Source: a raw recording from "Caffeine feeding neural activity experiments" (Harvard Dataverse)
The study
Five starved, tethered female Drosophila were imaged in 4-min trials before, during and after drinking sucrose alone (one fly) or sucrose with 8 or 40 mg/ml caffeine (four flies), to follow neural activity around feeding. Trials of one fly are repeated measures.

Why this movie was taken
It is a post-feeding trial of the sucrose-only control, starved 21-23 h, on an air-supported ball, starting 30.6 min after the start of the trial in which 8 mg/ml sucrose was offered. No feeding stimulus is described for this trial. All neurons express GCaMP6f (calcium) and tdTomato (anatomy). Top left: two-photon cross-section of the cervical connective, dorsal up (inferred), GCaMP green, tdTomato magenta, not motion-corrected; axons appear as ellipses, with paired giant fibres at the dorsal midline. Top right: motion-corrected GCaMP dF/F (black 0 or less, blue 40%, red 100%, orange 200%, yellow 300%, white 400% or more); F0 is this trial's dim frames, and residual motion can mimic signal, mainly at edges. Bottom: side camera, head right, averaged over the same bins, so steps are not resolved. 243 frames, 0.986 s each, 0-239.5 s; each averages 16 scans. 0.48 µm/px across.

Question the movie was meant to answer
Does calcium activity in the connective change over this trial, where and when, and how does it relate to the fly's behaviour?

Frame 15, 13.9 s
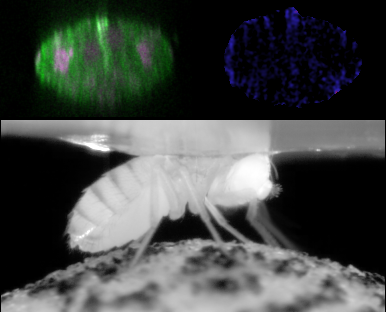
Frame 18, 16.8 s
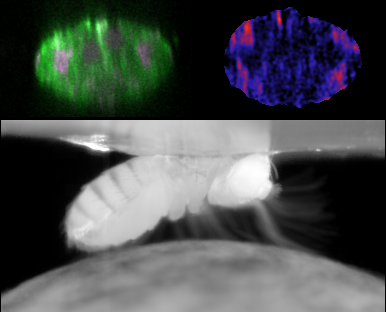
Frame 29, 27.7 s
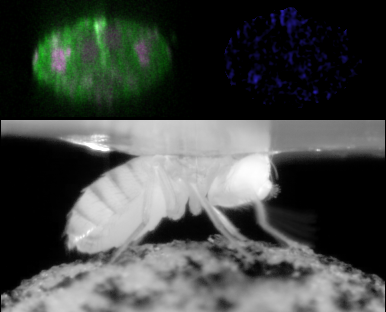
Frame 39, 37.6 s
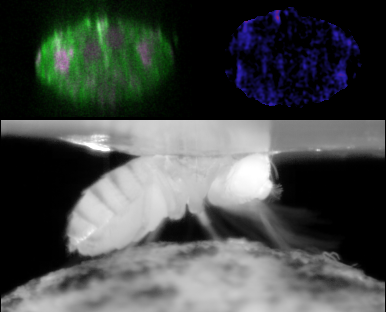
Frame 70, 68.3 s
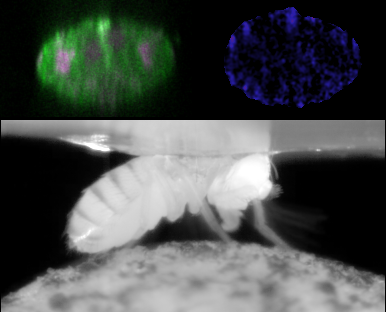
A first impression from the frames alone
Paired dorsal midline axons burst while the fly stands, outside the walking pattern. Seen (earlier notes): at 44.4 s the pair jumps from about 20% to roughly 130-180% dF/F on a still ball with middle and hind legs planted, while the rest of the connective is silent. It halves within a second, is nearly gone by 46.3 s, and brightens in raw GCaMP without connective displacement. The pair also rose at 7.9-8.9 s as the ball nearly stopped and then turned. One member is the focus that recurs in walking; the other stayed low at 14.8-16.8 s, so the two are separable. Other foreleg sweeps brought near-silence. Inference: the second axon group may carry a discrete command or report, such as settling the forelegs, starting proboscis extension (first recognised at 46.3 s) or preparing the next bout (vigorous by 47.5 s). Two events cannot decide between these.

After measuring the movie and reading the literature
Separate nerve fibres flash at some stops
In one fly, a few nerve fibres on one side of the top of the neck cord flashed for about one to three seconds on rare occasions, some near stops, and they are separate from the fibre between them that lights up in walking; what the flashes are for is not known.

What cannot be tested here comes first: no full-rate video, no other on-ball trial of this fly and no identified cells were available, so the purpose of the signal is open.

In this fly one dorsal nerve fibre lights up in bout after bout of walking. The first reader saw a neighbouring group flash at 44.4 s while the rest of the connective was dark, and thought one member was the walking focus.

The flash is real. The group rises from 7-14% to 92-148% dF/F in one frame while the remainder is at 3.5%, and falls over the next two. Raw GCaMP aligned to tdTomato rises three- to fourfold; tdTomato rises too, but only 20-35% at this event (up to about 55% at others), and the image is displaced no more than in the frame before. Averaging 16 scans and smoothing can merge fibres and hide timing, but not create this rise.

The anatomy needs correcting. The walking fibre sits on a tdTomato-bright spot; the burst comes from profiles on either side of it. The rightmost focus barely follows the rest of the connective (r=0.13, against 0.62 for the walking focus). The leftmost follows it partly (r=0.51) and also rises in walking, so the group is not a uniform unit. The trough between the peaks is shallower in the other events.

There are three strong events and one moderate event, in two trials of one fly: frames 10 and 46 here, 97-98 and 81 in the feeding trial. None of three other flies shows a pattern that can be matched.

Are they stop signals? Both strong events here fall near ball stops, but 23 of 25 stops lack a strong one, one event peaks as movement resumes, and stop windows cover up to 41% of the trial, so two of two could be chance (about 0.17). In the feeding trial one strong event stands against 30 moments when limbs sharpen. Proboscis extension is a poor general match (22 hand-chosen frames at 0-20%), although the proboscis does appear just after the 44-s burst and is hidden by the drop in feeding. Foreleg sweeps and walking starts also match poorly.

The best guess, at about 40%, is a state signal used at a minority of halts, such as bracing or pushing. The nearest published cells are Brake neurons, active in only some halts, with ball-pushing or grooming, and dorsal moonwalker ascending neurons, active when all six legs push on the ball. Neither is identified here. The passages read in the source paper do not describe the event. What is new is small: a one-sided flanking arrangement and four transients in one fly.

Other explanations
1. Spontaneous or unrelated to behaviour (about 30%): few events, chance bound 0.17; not excluded.
2. Ball-push or six-leg brace, as in dorsal moonwalker ascending or Brake neurons (about 15%, inside the 40%): fits sporadic use; against - no push resolved at 1 fps, ball lowered in feeding, one-sided signal while left and right dMANs correlate at r=0.96.
3. Proboscis or feeding-related (about 8%): for - mouthpart region brightens over frames 45-47 (70, 92, 108) and the proboscis is clear by 48; the drop hides the mouth in the feeding trial. Against - 22 frames chosen at or beside proboscis-out stills have flank index 0-20%, mostly 0-2% (chosen by hand, not every one viewed); no proboscis seen in frame 10.
4. Foreleg sweep (about 8%): high-zone blur vs C rho=0.13; 46 at the 44th percentile, 10 at the 93rd. Of 50 still-ball sweep frames only frame 9 has C>30% (frame 46 fell below the sweep threshold).
5. Preparing to walk (about 7%): 2 of 19 ball starts follow a strong event; 0 of 5 walking-focus onsets did (C at most 28%).
6. Motion or registration artefact (about 4%): foci sit on the dorsal edge and tdTomato rises somewhat; against - two- to threefold larger-than-reference GCaMP change in raw pixels, same place in two trials.
7. Walking axon shifted sideways (about 3%): excluded for frame 46 by the tdTomato spot.

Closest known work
Nearest: PMC11446846 (Sapkal 2024; opened, passages read): Brake ascending neurons active in only a subset of halts, with ball-pushing or grooming. Same: sporadic recruitment. Differs: identified cells, imaged in the VNC, behaviour scored at full rate.
PMC6197219 (Chen 2018; opened, passages read): dorsal moonwalker ascending pair in the same connective view fires when all six legs push the ball. Same: discrete dorsal transients. Differs: sparse line, bilateral, tied to ball rotation.
PMC10076225 (Chen 2023; opened, passages read): ascending neurons for rest, foreleg movement, eye grooming, proboscis extension. Differs: no such cluster in the passages read.
PMC9605690 (Aymanns 2022; opened, passages read): about 60% of descending neurons encode walking, dorsally spread; head grooming mainly ventral; few for rest.
PMC9411199: source method (opened).
Left as new: only the one-sided flanking arrangement and its few transients in one fly.

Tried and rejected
Two-template fit (burst frame 46, walking frame 50) over all frames: burst coefficient 1.0 at 46 by definition, 0.80 at 10, 0.41 at 47, 0.40 at 9, 0.38 at 11, 0.33 at 129; frame 2 scores 0.32 but does not look like the burst (r=0.02). Blob near the antenna in 45-47: equally bright in many frames with C at 0. Foreleg height zones: rho 0.11-0.24. Other flies: high-caffeine fly 1 has brief events beside a sustained dorsal focus (e.g. 104, 133) with proboscis out and the ball often turning; fly 3 has dorsal and lateral foci together; fly 2 only weak ones; none could be matched. Whether averaging made it: frames average 16 scans with 3x3 binning and smoothing, which can merge axons (hence 2-3, not a count), shorten or hide timing, and blur legs, but cannot by itself create a threefold local GCaMP rise in one frame.

